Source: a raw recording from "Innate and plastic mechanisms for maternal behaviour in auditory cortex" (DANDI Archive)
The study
Isolated mouse pups emit ultrasonic distress calls, and virgin females can learn to retrieve them while co-housed with a mother and litter. The authors imaged calcium in excitatory or inhibitory neurons of female auditory cortex while playing tones, pup calls and time-morphed calls, to ask how much sensitivity to calls is innate and how experience and oxytocin shape it.

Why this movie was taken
It is one of many recordings following co-housed virgins, tested for retrieval every 12 h, at naive baseline, 24 h before first retrieval, first retrieval and 24 h after. This one is from 24 h before. Prototypical calls (most common inter-syllable interval; the session name lists 71b, j6a, 61f) were played; sound times are not stored. One grey panel shows a calcium indicator (type not recorded) in inhibitory neurons in vivo; brighter means more calcium, which rises with firing. C57BL/6. The clip lasts 59.14 s, 232 frames about 0.26 s apart, from raw frames 125-358 of 1220. Three-frame running mean (0.8 s), slight smoothing, fixed contrast, enlarged 1.5-fold; no motion or bleaching correction, so tissue movement may also alter brightness. Scale not recorded. The excerpt was not chosen for its content.

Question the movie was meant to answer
Do inhibitory neurons change their calcium signal while prototypical calls are played at this stage, and if so, which cells and when?

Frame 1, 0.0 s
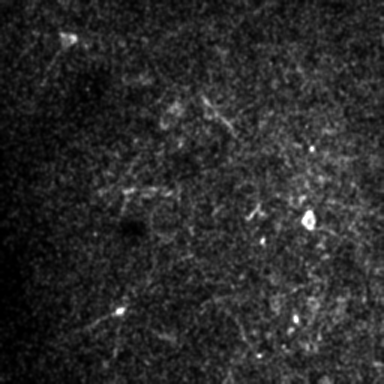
Sparse inhibitory neurons of the female's auditory cortex are caught here at an unknown moment relative to the calls, with most of them at low calcium signal. These GABA-releasing cells, mainly parvalbumin, somatostatin and VIP types in mouse cortex, set how strongly and how precisely excitatory neurons respond to sound. When they spike, voltage-gated channels admit calcium, the indicator brightens within a fraction of a second, and the signal fades more slowly as calcium is pumped out.

One soma stands out: its cytoplasm is bright around a dimmer nucleus, as expected of an indicator largely excluded from the nucleus, and a thin process leaves it. A second, dimmer soma far from it and a small compact body elsewhere also send out fine processes, probably dendrites. Isolated segments and bright spots are probably neurites crossing the optical plane, and the dark patches may be blood vessels. Faint rings suggest weakly labelled or quiet cells.

One frame cannot tell whether the bright soma is firing, rich in indicator or unhealthy; only change over time can. The experiment asks whether prototypical pup calls recruit or suppress these cells a day before this virgin first retrieves, when experience and oxytocin may be reshaping inhibition.

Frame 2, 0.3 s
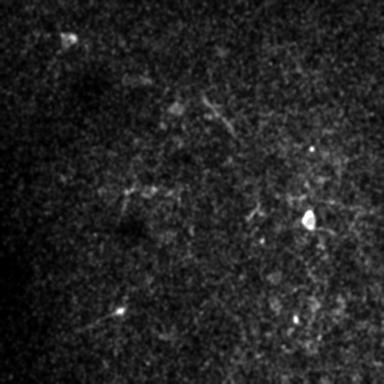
Calcium is probably draining from the fine processes of these inhibitory neurons while their cell bodies hold nearly steady. Over this quarter second the oblique neurite, the forked neurite, the compact cell and several bright spots all lose roughly a tenth to a third of their signal, and the surrounding neuropil, a mesh of thin dendrites and axons, dims by about a fifth. The bright soma keeps its signal and the dimmer distant one falls by less than a tenth, so neither soma shows a burst or clear suppression.

The one process that goes the other way is the neurite leaving the bright soma, which becomes slightly clearer. Clearance after an earlier shared rise would explain the common direction of the rest, since thin processes have little volume and lose calcium quickly. A small shift in tissue depth is the main alternative, because structures thinner than the optical section change brightness most when displaced (PMC7318612), but no cell body is replaced or loses its outline. Because the averaged frames overlap, the true fall may be steeper. Whatever raised the calcium came before the clip, so it cannot be related to a call.

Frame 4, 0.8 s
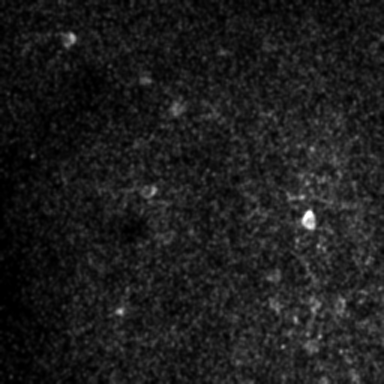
Calcium keeps falling in the processes of these inhibitory neurons, with no sign yet of a somatic response to sound. By 0.8 s the oblique neurite and the forked one have lost about three quarters of their starting signal, the compact cell about half and the brightest spots more than half, while neuropil dims by about a third. The dimmer distant soma falls by about a quarter, more slowly than the thin processes, as expected if clearance is quicker where surface is large relative to volume.

The process leaving the bright soma follows its own course: it brightens until 0.5 s, then loses more than half its signal by 0.8 s, while the bright soma itself barely changes. A single shift of depth would not readily delay one process relative to the others, so this favours calcium decaying separately in different cells, though slight movement cannot be excluded.

One faint cell in the middle of the field becomes easier to see as a ring around a dark nucleus. It brightens only modestly, close to the noise for so dim a cell, and mainly stands out because the neurites crossing beside it have darkened.

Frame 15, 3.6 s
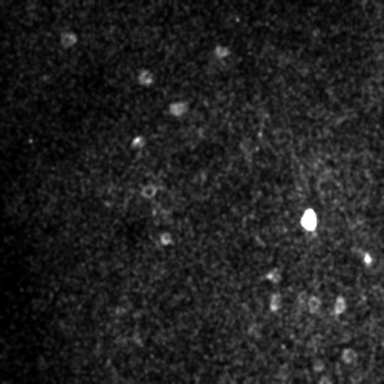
A shared calcium rise passes through the inhibitory neurons: about ten of the fifteen clearest somata climb above their usual range within two seconds. From about 1.8 s the bright soma, the cell beneath the central pair, the right-hand cell of the lower row and the cell above that row brighten first. A small, intense body beyond the bright soma, the left cell of the row and the cell by the dark patch follow, peaking near 3.6 s. Some show two steps, near 2.3 and 3.6 s. The bright soma reaches roughly three times its lower level at its unsaturated rim; its nucleus disappears largely because the display saturates.

Bursts of firing fit best. Each cell has its own timing, cells between them such as the left of the lower pair stay steady, and nothing visible is lost from the somata as others brighten. Meanwhile the compact cell and uppermost soma finish their decline from the start. Depth movement of a few micrometres would change a soma relatively little (PMC7318612), though it could contribute for small or grazing bodies.

The trigger is unknown. Calls could recruit several interneurons like this, but so could arousal or movement, and sound times are missing.

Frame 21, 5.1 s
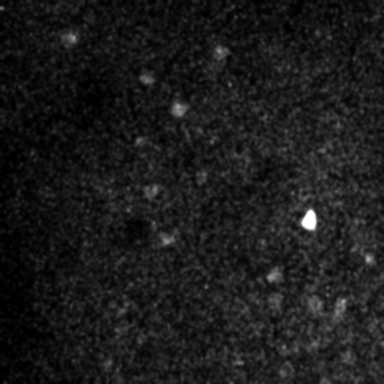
The shared calcium rise subsides, and the inhibitory neurons come down at different rates. The cell beneath the central pair loses most of its signal by 5.1 s, the left cell of the lower row more than half, and the small, intense body about half. The cell above the row and the cell by the dark patch stay raised for longer. The bright soma falls by about a fifth but remains saturated in its interior, so its true decline is hidden.

Two cells peak late: an upper soma near 4.6 s, and a faint soma between neighbours, which more than doubles between about 4 and 5 s before fading. Falls lasting one to two seconds suit clearance after bursts, and staggered peaks suit cells firing for different lengths of time. Variation in calcium buffering between interneuron types could add to the spread.

The outlines of the fainter cells flicker, including the ringed cell in the middle, but for cells this dim that is within photon noise and need not mean a change in depth. None of this fading shows suppression by calls, since the cells are returning from a high level. What started the rise remains unknown.

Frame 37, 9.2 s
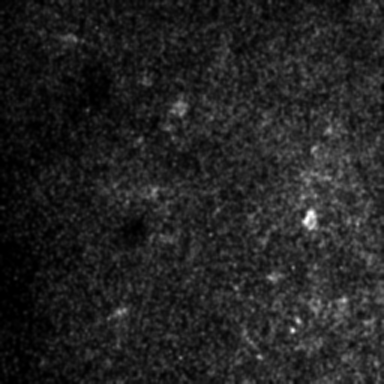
The shared somatic rise ends here, and a separate event begins in the fine processes. Until about 6.4 s it has a tail: the small, intense body and the right-hand cell of the lower row brighten again near 6 s, without the bright soma, as further firing in single cells would do. Then most somata settle to a low level by about 7.2 s. The bright soma falls back over the same time and its nucleus reappears inside a bright ring as the interior drops below display saturation. Calcium clearance explains this without any change of depth. The cell above the row brightens once more near 8.2 s.

From about 9.0 s the neuropil brightens quickly, most strongly around and above the bright soma. Neurites and bright spots emerge near the lower edge, and the compact cell more than doubles within a quarter second. The bright soma does not join in, and the uppermost soma changes no more than its noise. Calcium is probably rising in many dendrites and axons at once. The haze and extra photon noise make the somata look blurred, so their apparent fading is not good evidence of suppression. A sudden depth shift remains possible but would have to spare the cell bodies.

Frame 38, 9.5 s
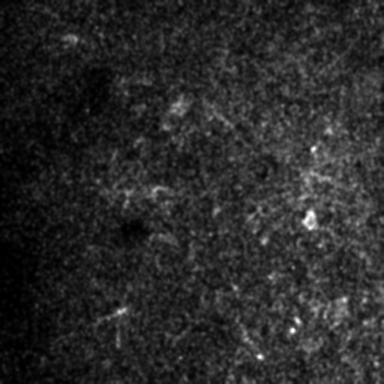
Calcium is probably rising together in many processes of the inhibitory network, while most cell bodies stay near rest. The field as a whole has gained about half its resting signal since the start of the event near 9 s. The compact cell brightens with its long oblique process and a short side branch, and the oblique neurite beside the central cells and the compact spot above the bright soma sharpen within this quarter second. These structures were also lit as the clip opened, so the same processes have been engaged at least twice.

Many of these neurites may belong to cells whose bodies lie above or below the plane, so a rise in dendrites and axons need not appear in local somata. The central somata keep their places and outlines beneath the brighter mesh, which favours activity over sliding tissue; a depth change should have dimmed or replaced some of them. The bright soma hardly changes, though the process leaving it brightens, and the uppermost soma begins to regain its bright cap.

A call, a bout of movement or a change in arousal could each drive such a broad event. Without sound times none can be chosen.

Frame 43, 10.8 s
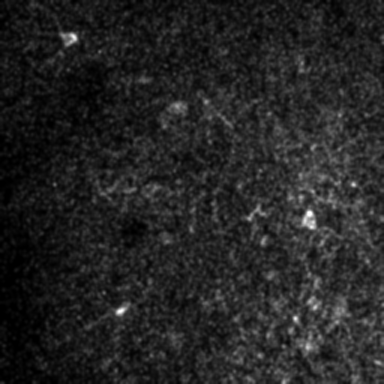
The neurite event peaks at about 10.0 s, when the field is nearly 80% brighter than at rest, and the uppermost soma gives the clearest somatic response within it. Between 9.2 and 10.5 s this inhibitory neuron more than triples, forms a bright ring around a dimmer nucleus and lights several dendrite-like processes. Calcium rising through one cell and its own dendrites would look like this. The compact cell also peaks near 10.2 s, at more than six times its resting signal, along with its processes.

The peaks are slightly staggered: the oblique neurite and bright spots at 10.0 s, the compact cell next, then the forked neurite, the process from the bright soma and the uppermost soma near 10.5 s. The neuropil is already falling by 10.8 s while the uppermost soma remains high. A stepwise slide through the tissue could imitate this order, but the pre-existing somata are still there under the brighter mesh, which is hard to reconcile with a new depth.

The bright soma shows no transient and stays at or slightly below its usual level, so the recruitment is selective. Whether a call caused it is unknown.

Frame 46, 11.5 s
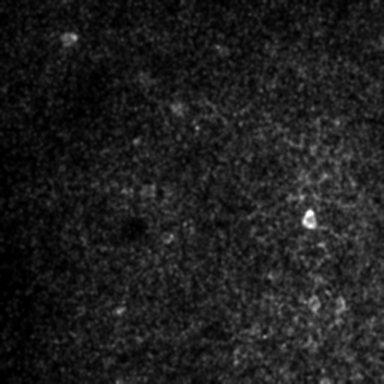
Calcium clears from the neurites and the inhibitory network returns toward rest. The field lost half its extra signal about 0.8 s after the peak, and by 11.5 s the forked neurite and bright spots have faded, the compact cell is down to about a third of its peak and its long process is nearly lost. The uppermost soma declines more slowly and keeps some extra signal, as a large cell body would if it had fired for longer or clears calcium less quickly than thin processes.

The two somata below the bright one and the faint cell beside the dark patch look sharper again. They were probably there throughout: the haze and noise of the bright neuropil hid them, and their return needs neither a calcium rise nor a change of depth.

The bright soma recovers to its usual range and looks fuller, with a dim nucleus inside the ring, but shows no distinct transient. Its thin process stays visible into this decline. The whole rise and fall took about 3 s, similar to a brief bout of activity reported by a calcium indicator. Selective recruitment of the uppermost cell and the compact cell is the strongest result.

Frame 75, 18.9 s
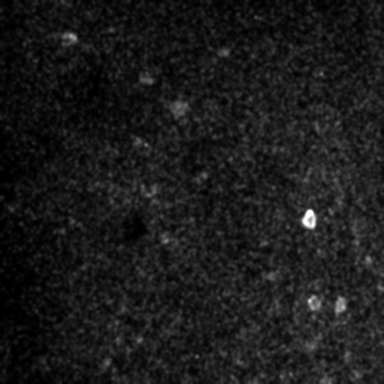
A local group of inhibitory neurons raises its calcium, led by the bright soma. Its cytoplasm falls to a low level by about 14 s, climbs from 14.6 s, reaches nearly twice that level or more around 16.5–17.5 s and recovers much of the way by 18.9 s. Its outline scales up with little change of shape, and the nucleus is hidden near 16.9 s mainly by display saturation, so sustained firing is a better explanation than a new section through the cell.

Three neighbours join with their own timing. The left cell of the lower pair rises first, near 14.8 s, and again near 18.4 s. The right cell peaks at 15.9 s and more strongly at 18.2 s. The small body beyond the bright soma peaks at 15.9 s and fades slowly. The distant upper somata change much less, and the neurites and bright spots seen at 10 s do not relight.

Most of these cells also rose in the wave around 2–6 s, so they may share input, perhaps common excitation or local coupling between interneurons. Small movement could alter brightness too, but not readily on separate schedules. Without sound times, this cannot be called a response to pup calls.

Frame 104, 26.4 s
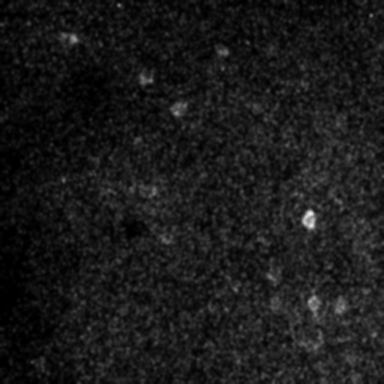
The inhibitory neurons return to a mostly quiet state with no shared transient. The bright soma shows a small shoulder near 20.0 s, then falls to its resting level by about 21 s, where its nucleus is distinct again, and stays there to 26.4 s apart from small fluctuations. The decline after its high near 17 s is therefore complete within a few seconds, as clearance after sustained firing would predict.

The other changes are small and uncoordinated. The right cell of the lower pair dips near 21.5 s and recovers by 23 s. One upper soma halves between 20 and 21 s, stays low until about 22.5 s and recovers by 24 s, its neighbour rises briefly near 24 s, and the left cell of the pair stays close to its usual level. These could reflect low, irregular firing, with brief inhibition of the upper cell possible, but they are only slightly larger than the noise for cells this dim, and the flicker of their rings carries little information.

The neurites that lit at 10 s stay dim, and nothing broad occurs about 10 s after that event. This stretch is a useful baseline for the larger rises.

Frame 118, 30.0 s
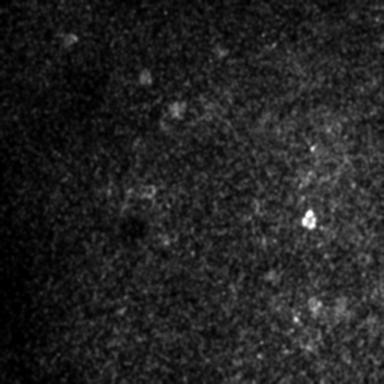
A second neurite event begins after a few seconds of modest somatic activity. The bright soma rises by roughly a quarter above its resting level by 28.7–29.2 s, two upper somata brighten and the left cell of the lower pair is briefly raised near 28.7 s, all before the neuropil changes. The uppermost soma dips at the same time. A little extra firing in some cells, perhaps with inhibition of another, could do this, but each change is small.

From about 29.5 s calcium probably rises in fine dendrites and axons across the field. By 30.0 s the field has gained about a quarter of its resting signal, the compact spot above the bright soma is strongly lit, and other fine strands and spots emerge near the lower pair and beside the central cells. The same processes brightened near 10 s. The pair's rings look blurred, probably because of the brighter haze around them.

The bright soma does not brighten further with the neuropil; its three-lobed outline at 30.0 s is probably noise on a cell near display saturation. The cause could be a call, movement or arousal, and small tissue displacement cannot be excluded.

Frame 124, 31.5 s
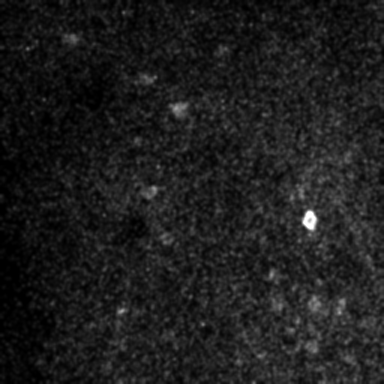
The second neurite event peaks at about 30.4 s and clears by 31.5 s, again without a matching response in most somata. At its height the field is about 50% brighter than at rest. The compact cell, the oblique neurite beside the central cells, the forked neurite and the bright spots near the lower row all light up, as they did near 10 s and at the start. The signal falls by half in about 0.5 s, as quick clearance from thin processes would predict.

Recruitment differs from before. The uppermost soma, which more than tripled near 10 s, rises only slightly, and the compact cell and oblique neurite are weaker, while the spot above the bright soma is almost as strong. Such variation suits cells being driven to different degrees; a return to one tissue depth should restore the same picture. The row below the bright soma looks more compact as the haze clears.

The bright soma rises separately, to about 1.4 times its usual level by 31.2 s, as the neurites fade, and remains high at 31.5 s. A brief burst is plausible. The event comes about 20 s after the previous one, which may matter if sounds were regularly spaced, but sound times are missing.

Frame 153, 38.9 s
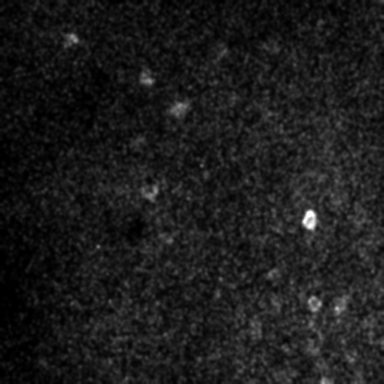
The inhibitory neurons show only small, separate changes, and true tissue movement appears briefly here. The bright soma stays moderately raised until about 34 s, settles near its usual level by 34.8 s, reaches a low near 36.5–37 s and climbs again by 38.9 s. Around 36.1–37.1 s the whole field slides sideways together by up to about a fifth of the bright soma's width and then returns. That movement may also include depth, so the bright cell's even, dim profile then is weak evidence of lower calcium.

The left cell of the lower pair brightens at about the same time, but stays raised by a tenth to a third until 38.9 s, well after the tissue has returned, as a clean ring. That persistence favours a calcium rise, although movement may have triggered it or altered its early part: some cortical interneurons fire more when a mouse moves. One upper soma also brightens by 38.9 s.

The differing times argue against one shared response to a call. The neurites that lit near 10 and 30 s stay dim while the tissue slides, so this displacement alone did not reproduce those events.

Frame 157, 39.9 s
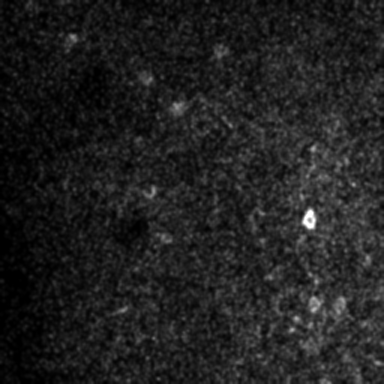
A third neurite event begins, preceded by a calcium rise in the bright inhibitory neuron. The bright soma climbs from 38.4 s to about 1.4 times its usual level at 39.4 s, before the neuropil changes, and is already falling at 39.9 s. It also rose modestly in the seconds before the 30 s event, though not before the 10 s one. Movement or arousal could engage this cell slightly ahead of the wider network, but three events are too few to establish an order.

From about 39.6 s calcium probably rises again in fine dendrites and axons. By 39.9 s the field has gained about a quarter of its resting signal: the compact spot and a beaded strand above the bright soma, the oblique neurite beside the central cells, a segment in the lower field and the spots near the lower pair are all brightening, with the forked neurite just emerging. The compact cell is only starting to brighten.

One upper soma fades as its neighbour becomes brighter, so the cell bodies are not simply following the neuropil. Separate firing in the two cells explains this more easily than a common shift in depth, which is not excluded.

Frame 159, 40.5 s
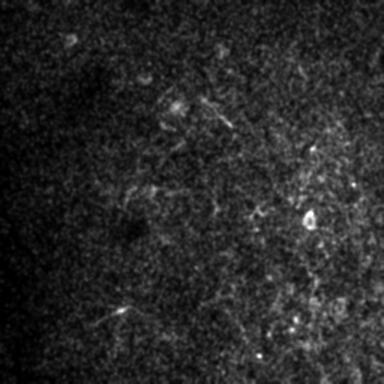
The neurite event nears its peak, with the field about 50% brighter than at rest. Within half a second the compact cell regains its bright body and fine processes on both sides, the oblique neurite beside the central cells more than doubles and the forked neurite near the bright soma lights up. Calcium is probably rising across many dendrites and axons together, much as near 10 and 30 s, and the interval since the 30 s event is about 10 s, half the previous interval. A regular driver such as repeated sounds would fit this spacing, but cannot be checked without sound times.

The central and upper somata keep their places and outlines while processes brighten around them, which argues against a new tissue depth. The lower pair and the cell by the dark patch look less distinct mainly because the haze around them is brighter.

The bright soma returns from its high at 39.4 s to its usual level, its ring thinning around a clearer nucleus. Clearance over about a second would explain this, and it shows that the bright cell and the neurites follow separate courses. It gives no clear evidence of suppression.

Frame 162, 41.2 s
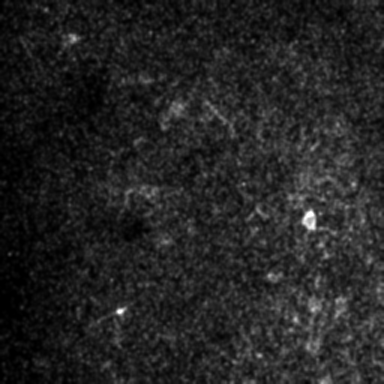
Calcium is now clearing from the neurites, while the compact cell peaks late. The field is brightest at about 40.7 s and is falling by 41.2 s. The spot above the bright soma dims first, to a short strand, the oblique neurite has lost about a third, and the lower neurite and the spots near the lower pair fade. The compact cell peaks near 41.0 s and its body stays bright as its processes thin. The uppermost soma rises only a little above its usual level, far less than near 10 s.

This order, with spots and thin neurites leading and the compact body lagging, resembles the 10 s event. A cell body with more volume should gain and lose calcium more slowly than thin processes, so the sequence fits activity. Tissue sliding through the plane could also repeat an order, but the somata have not been replaced, and the upper cells respond differently each time.

The bright soma recovers modestly, and the process leaving it is bright from 40.7 s. Some firing in this cell is possible, but the rise is small and not far beyond its usual fluctuations.

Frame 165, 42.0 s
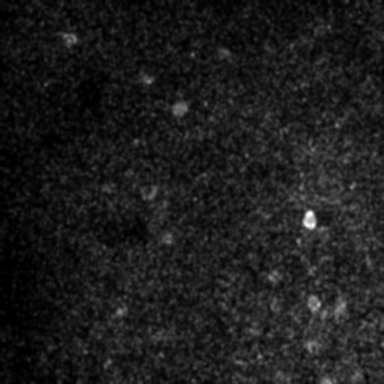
The neurite event ends and the inhibitory neurons return to rest. The oblique neurite, the forked neurite and the bright spots fade steadily and are almost lost by 42.0 s; the field, which had lost half its extra signal by 41.5 s, is close to baseline. The compact cell still holds about twice its resting signal, clearing more slowly than the thin processes. The whole event lasted a little over 2 s, like the ones near 10 and 30 s.

The left cell of the lower pair and the cell by the dark patch stand out as rings again because the haze around them has cleared. They were not switched on at this moment, and no new depth is needed to explain them.

The bright soma dims by about a fifth after 41.5 s, returning to its usual level. Its nucleus looks less distinct because the surrounding cytoplasm has become dimmer, and its process shortens as its own signal falls. Neither points to a separate burst.

The events recur with similar duration but with different somata involved. That pattern favours recurring input to the network, from sounds, movement or arousal, over the same depth coming back into view.

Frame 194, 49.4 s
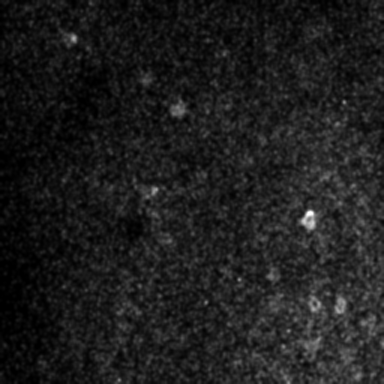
The inhibitory neurons show small, partly separate rises and then a quiet dip in the bright one. Near 43.3 s calcium rises again, weakly, in a few processes: the compact cell and the process leaving the bright soma brighten for about a second, far less than in the event near 40 s. The bright soma then rises to about 1.25 times its usual level by 43.8–44.3 s and is falling at 44.5 s. The right cell of the lower pair also brightens around 43.8 s, and two upper somata by about 44–45 s, so there may be a small shared component.

The bright soma next falls below its usual level, reaching its low at about 46–48 s, with a distinct ring, and recovers by 49.4 s. Two upper somata are nearly lost near 47 s, while the central soma persists and the left cell of the pair rises slightly. Brief inhibition or reduced firing is possible in the cells that dim, but the changes are close to the noise for the faint upper ones.

By 49.4 s the lower pair appear as clean rings, the right one brightening. The long neurites remain dim, and no broad event interrupts this interval.

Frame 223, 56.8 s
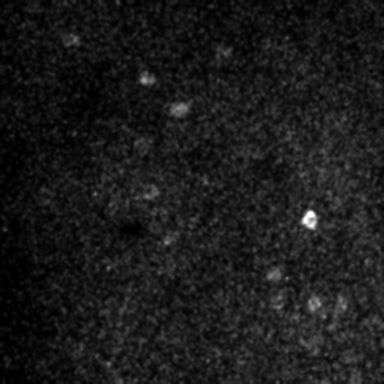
A second shared somatic rise involves the bright inhibitory neuron and several neighbours. The bright soma climbs from 49.7 s, reaches nearly 1.6 times its resting level by 50.7 s, stays high to 52.0 s and returns by 53.3 s. The right cell of the lower pair peaks at 50.4 s, a cell near the lower edge at 50.7 s, the cell beneath the central pair at 50.9 s and the faint cell left of the lower pair at 51.5 s. These cells also brightened in the wave around 2–4 s, which suggests common input. Their outlines stay in place and their peaks are staggered, so bursts of firing explain this better than depth movement.

The uppermost soma falls to about half its usual level at 50.2 s, as the others rise, then recovers. Inhibition by the active interneurons is possible, though one dip cannot show it.

The neurites stay dim. The onset comes about 10 s after that of the neurite event near 40 s, so a regularly repeated stimulus remains possible.

From about 55 s one upper soma rises to nearly twice its usual level and the central soma is slightly brighter. The uppermost soma dips again at 56.8 s. These are separate, smaller changes.

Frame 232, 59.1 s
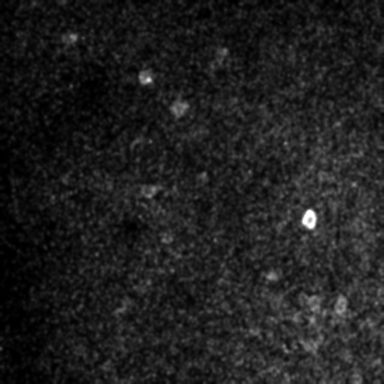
One upper inhibitory neuron gives the clearest calcium rise of these last seconds. The upper soma already raised near 55 s climbs again to more than twice its usual level by 58.4 s and stays high to the end. Most neighbouring somata keep their places and their brightness, so a burst in this cell is plausible. The cell above the lower pair, raised at 57.3 s, falls back by 58.9 s, which argues against one shared response.

The bright soma rises modestly, to about 1.4 times its resting level at 58.1–58.4 s, narrowing its visible nucleus. A brief burst could do this, but it is smaller than its rises near 3.6, 17 and 51 s. The lower pair stay near their usual levels; their changing sharpness is within the noise for dim cells. Neuropil becomes hazier in the last frames, perhaps the start of another rise that the clip does not complete.

Over the minute these interneurons fire, or at least raise calcium, in selected groups: somata near 2–6, 15–19 and 50–53 s, and fine processes near 10, 30 and 40 s. Assigning any of these to calls needs the sound times, and correction for movement would remove the remaining doubt.

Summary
Inhibitory neurons of auditory cortex release GABA to shape how excitatory cells respond to sound. Their firing admits calcium, which brightens the indicator until the calcium is cleared. Between events most of these cells kept a low, fairly steady signal, but two kinds of shared activity broke in.

Somata rose together around 2–6 s, when about ten of the fifteen clearest cells brightened, and in smaller groups at 15–19 and 50–53 s. The bright neuron took part each time, reaching roughly one and a half to three times its resting signal, with neighbours peaking at their own times.

Fine dendrites and axons lit up in separate events peaking near 10.0, 30.4 and 40.7 s, and were already fading from one at 0.0 s. The field brightened by about 80, 50 and 50%, rising and falling within 2–3 s. The resting somata kept their places and contrast beneath, and faint versions of the same neurites were present in quiet periods. Calcium rising in processes already in the plane is therefore likelier than tissue sliding to another depth. Small axial movement cannot be ruled out.

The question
Partly answered. Inhibitory neurons did change their calcium during this recording. The clearest were the bright cell (1.8–6, 15–19 and 50–53 s), the small body beyond it (2–7 and 16 s), the right cell of the lower pair (2, 6, 16, 18 and 50 s), the cell beneath the central pair (2–4 and 51 s), the uppermost soma and the compact cell (10 s, the compact cell also at 30 and 41 s), and one upper soma (55–59 s). None of these changes can be tied to a call, because sound times are missing. Suppression is weakly suggested by a dip in the uppermost soma at 50.2 s. Display saturation hides the size of the bright cell's rises, and photon noise hides small responses in dim cells.

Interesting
1. The neurite events lay about 20 and 10 s apart, and the last somatic wave began about 10 s after the onset of the third. Two other recordings from this mouse also tend to repeat at about 10 s. Regularly spaced sounds could pace the network, but nothing comparable occurred near 20 s and the evidence is modest. Sound times would test this at once; body video would test movement or arousal instead.

2. Neurites and somata were mostly recruited separately. The bright cell rose during somatic waves but not during the large neurite event at 10 s. The processes may belong to cells above or below the plane, or carry input that does not make local somata fire. Imaging several depths, with a calcium-independent second fluorophore, could separate these and exclude movement. Confidence in the separation is fairly high, in its cause low.

3. The bright cell's signal exceeded its neighbours' almost all minute, although its nucleus was usually dim. It may be a highly active subtype or one rich in indicator; a dim nucleus argues somewhat against overload. The difference is clear, the cause unknown. Subtype staining for parvalbumin, somatostatin and VIP, with targeted recording of spikes, would help.

